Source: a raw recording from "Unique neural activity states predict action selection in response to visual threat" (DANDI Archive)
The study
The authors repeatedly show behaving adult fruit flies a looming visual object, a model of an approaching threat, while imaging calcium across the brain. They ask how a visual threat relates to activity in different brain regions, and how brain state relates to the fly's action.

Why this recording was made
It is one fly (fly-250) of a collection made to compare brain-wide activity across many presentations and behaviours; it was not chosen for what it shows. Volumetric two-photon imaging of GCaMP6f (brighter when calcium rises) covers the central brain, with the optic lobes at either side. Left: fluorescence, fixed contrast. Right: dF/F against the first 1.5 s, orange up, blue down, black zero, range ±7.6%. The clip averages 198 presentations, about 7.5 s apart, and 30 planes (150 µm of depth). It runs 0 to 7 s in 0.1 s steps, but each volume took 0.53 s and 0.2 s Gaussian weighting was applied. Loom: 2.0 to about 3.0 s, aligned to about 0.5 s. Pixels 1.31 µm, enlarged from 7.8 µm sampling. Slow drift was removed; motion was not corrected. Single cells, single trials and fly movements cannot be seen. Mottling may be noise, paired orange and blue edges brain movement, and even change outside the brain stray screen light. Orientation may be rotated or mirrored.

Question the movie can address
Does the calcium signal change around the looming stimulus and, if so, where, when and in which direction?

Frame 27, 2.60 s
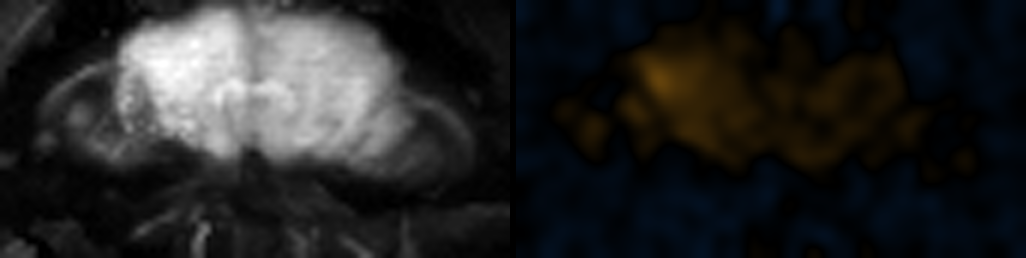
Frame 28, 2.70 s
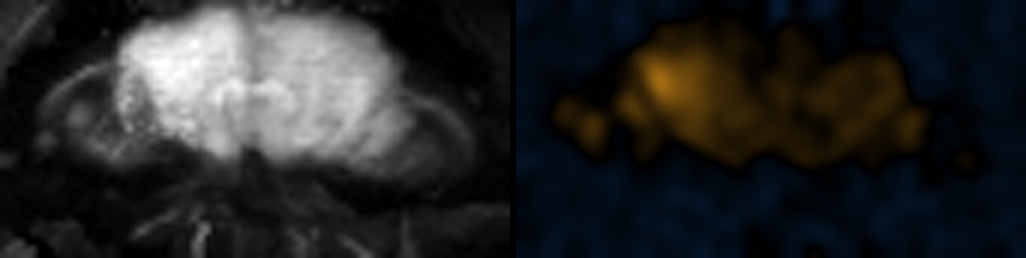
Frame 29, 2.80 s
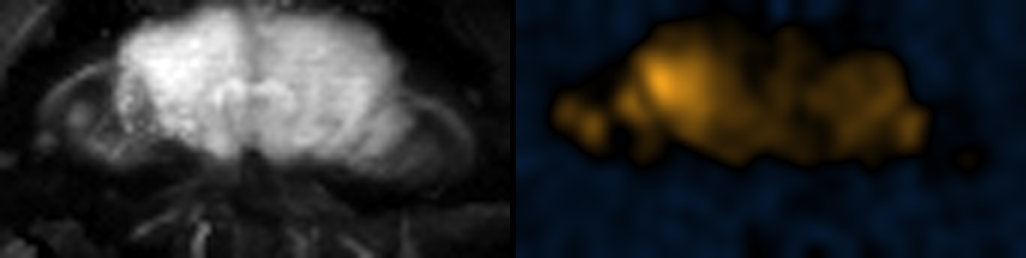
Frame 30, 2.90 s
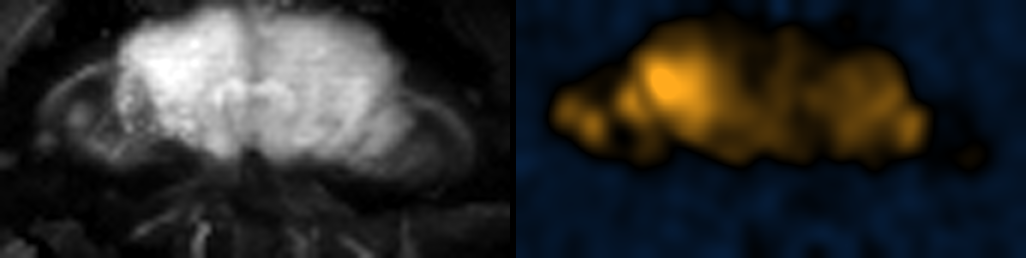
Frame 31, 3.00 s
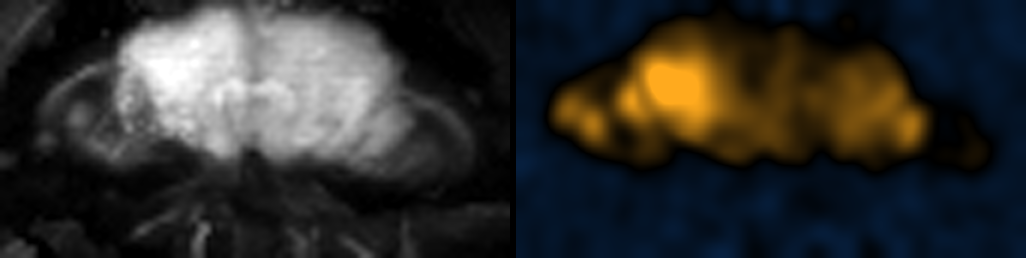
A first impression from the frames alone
The asymmetry may belong to one lateral region rather than to the whole hemisphere. Seen: the dimmer hemisphere's outer-edge spot lies about as far from the midline as the brighter side's optic-lobe border patch, not its main focus. That possible pair is only moderately unequal at 3.1 s (about 7.6% against 5.4% dF/F by the notes). The main focus reaches about 10%, while the area mirroring it shows only a diffuse, much weaker rise with no compact peak. Inference: one common factor, such as one-eye drive, background dilution or hemisphere-wide state, should scale both pairs alike. A focus-specific factor is therefore possible, for example a target selective for one part of visual space, or a lateralised arousal or motor region. Head tilt could make the mirrored places non-homologous, or leave the partner outside the 30 planes.

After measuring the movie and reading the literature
Uneven loom response is not confined to one region
When a dark object looms, this fly's brain responds more strongly on one side at the optic lobe, at the lobe's border and deeper in, so the imbalance does not belong to one central region, although the deep spot is more one-sided than the border patch.

What cannot be tested comes first: the loom's side, the fly's orientation and movements are not recorded, the eyes were not stimulated separately, and the volume is available only as a 150-µm average. Any cause given here is inferred.

The looming object drives a brief calcium rise in three places along each side of the brain: optic lobe, a patch at the lobe's border with the central brain, and a larger lateral focus. In fly-250 all three are stronger on image left, over an equal rise at the midline (2.46% against 2.38%).

The first reader's measurements hold. The border pair is at matched distance and differs 1.68-fold [1.49-1.92]; the focus differs 2.35-fold [2.07-2.72] after removal of clipped pixels. A mirrored focus weakened only as much as the border would have been plain, at 3.0 points of contrast against 1.4 seen.

The claim that the asymmetry belongs to one region does not hold. Border and lobe lean the same way, and do so in 3 of 3 strongly one-sided flies, 250, 227 and 234, out of five testable. The lobe's peaks are as unequal as the focus in fly-250 (2.39 [1.93-3.09]). Nor must one common cause give equal ratios: the border's raw change is equal on both sides (47 against 51) over unequal baselines, and a shared rise lies under both.

Several results go against a purely common drive. The whole lobe in fly-250 is only 1.74-fold unequal, like the border. Removing the midline rise widens the gap, to 2.11 for the border and 4.96 for the focus. In fly-242 border and focus lean left while the lobe does not. Against the opposite view, correcting for the dark level raises the border to 1.96, above two of the clipped focus measures, and the gap between focus and border is resolved in one fly of five. Fly-227 is compatible, 240 and 242 show none, and 234 leans the other way (focus 0.54, border 0.46).

Projection could have produced the differing ratios: head roll brings different tissue into the averaged planes on each side, and the left and right lobes visibly differ. Averaging 198 presentations hides whether the balance varies with behaviour. Neither readily produces the asymmetry of lobe and focus together, which is present in raw and relative signal.

The likeliest account is a stronger drive to one side's loom pathway, distorted by geometry. An added central step remains possible. One-sided loom responses with contralateral suppression are known in LC6 target cells (PMC7744102); calling the focus such a target would be a guess from position. The source paper was not found, so whether it plots this is unknown.

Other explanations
(a) Extra focus-specific visual factor on top of a shared drive, such as spatial selectivity or contralateral suppression: about 22%. For: focus and border ratios do not overlap in fly-250, whole-lobe ratio is like the border's, and the gap survives midline subtraction. Against: resolved in 1 of 5 testable flies; 234 leans the other way (focus 0.54, border 0.46); lobe peaks are as unequal as the focus.

(b) Geometry alone (roll, depth range, dilution): about 8% as sole cause, likely contributing. For: border raw dF is equal, and left and right lobes show different tissue. Against: lobe and focus differ in both raw dF and dF/F.

(c) Lateralised arousal or motor region: about 4%. Movements are not in the file, so untested. Against: the focus peaks with the lobe and has largely faded by 4 s.

(d) Motion, stray light or clipping: about 1%. Shifts sub-pixel, off-brain light subtracted, clipped pixels excluded.

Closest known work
Nearest: PMC7744102 (opened, passages). LC6G2 cells respond to looms on the ipsilateral but not the contralateral side, prefer part of the visual field and are suppressed by a simultaneous contralateral loom. Same: one-sided central loom signals that can differ from their visual input. Differs: identified cells and controlled azimuth. Left as new here: only the description of unequal left/right ratios along a coarse lobe-border-focus chain, resolved in one fly.
PMC5293491 (opened, passages): LC cells project to optic glomeruli, mostly in PVLP and PLP, and two tested types respond to looms. A possible substrate, by position only.
PMC9651947 (opened, passages): volumetric imaging of many glomeruli, with loom-responsive groups and shared gain. Differs: left glomeruli only.
PMC10263144 (opened, passages): descending neurons integrate looms from both eyes. Differs: electrophysiology; deeper stages can be less one-sided.
PMC10168698 (abstract only): walk-related global activity; a lead for the bilateral rise.

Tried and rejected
One region alone being unequal: rejected in fly-250, because lobe and border are unequal too. My own first reading, that the whole lobe matches the focus: narrowed, since only the lobe peaks do (2.39); the whole lobe is 1.74. That the focus exceeds the border under every correction: withdrawn (dark-level correction with clipped pixels reverses it). A clear chain with foci on both sides in all flies: withdrawn; the focus is compact above noise on both sides in 240, 242, 234 and weakly in 250, while in fly-227 the right one is marginal (0.68 against quiet maximum 0.48). In 240 and 250 the right peak also sits at the medial edge of the search area. Missed detection of a strong partner: rejected by injection. A consistent image-left bias of focus over border: seen with peak-picked discs, lost in a fixed box. Folding fly-228: no clear map. Lobe signal in fly-240 is unreliable: the left peak stays high late (3.6%) and the whole-lobe values are near zero.

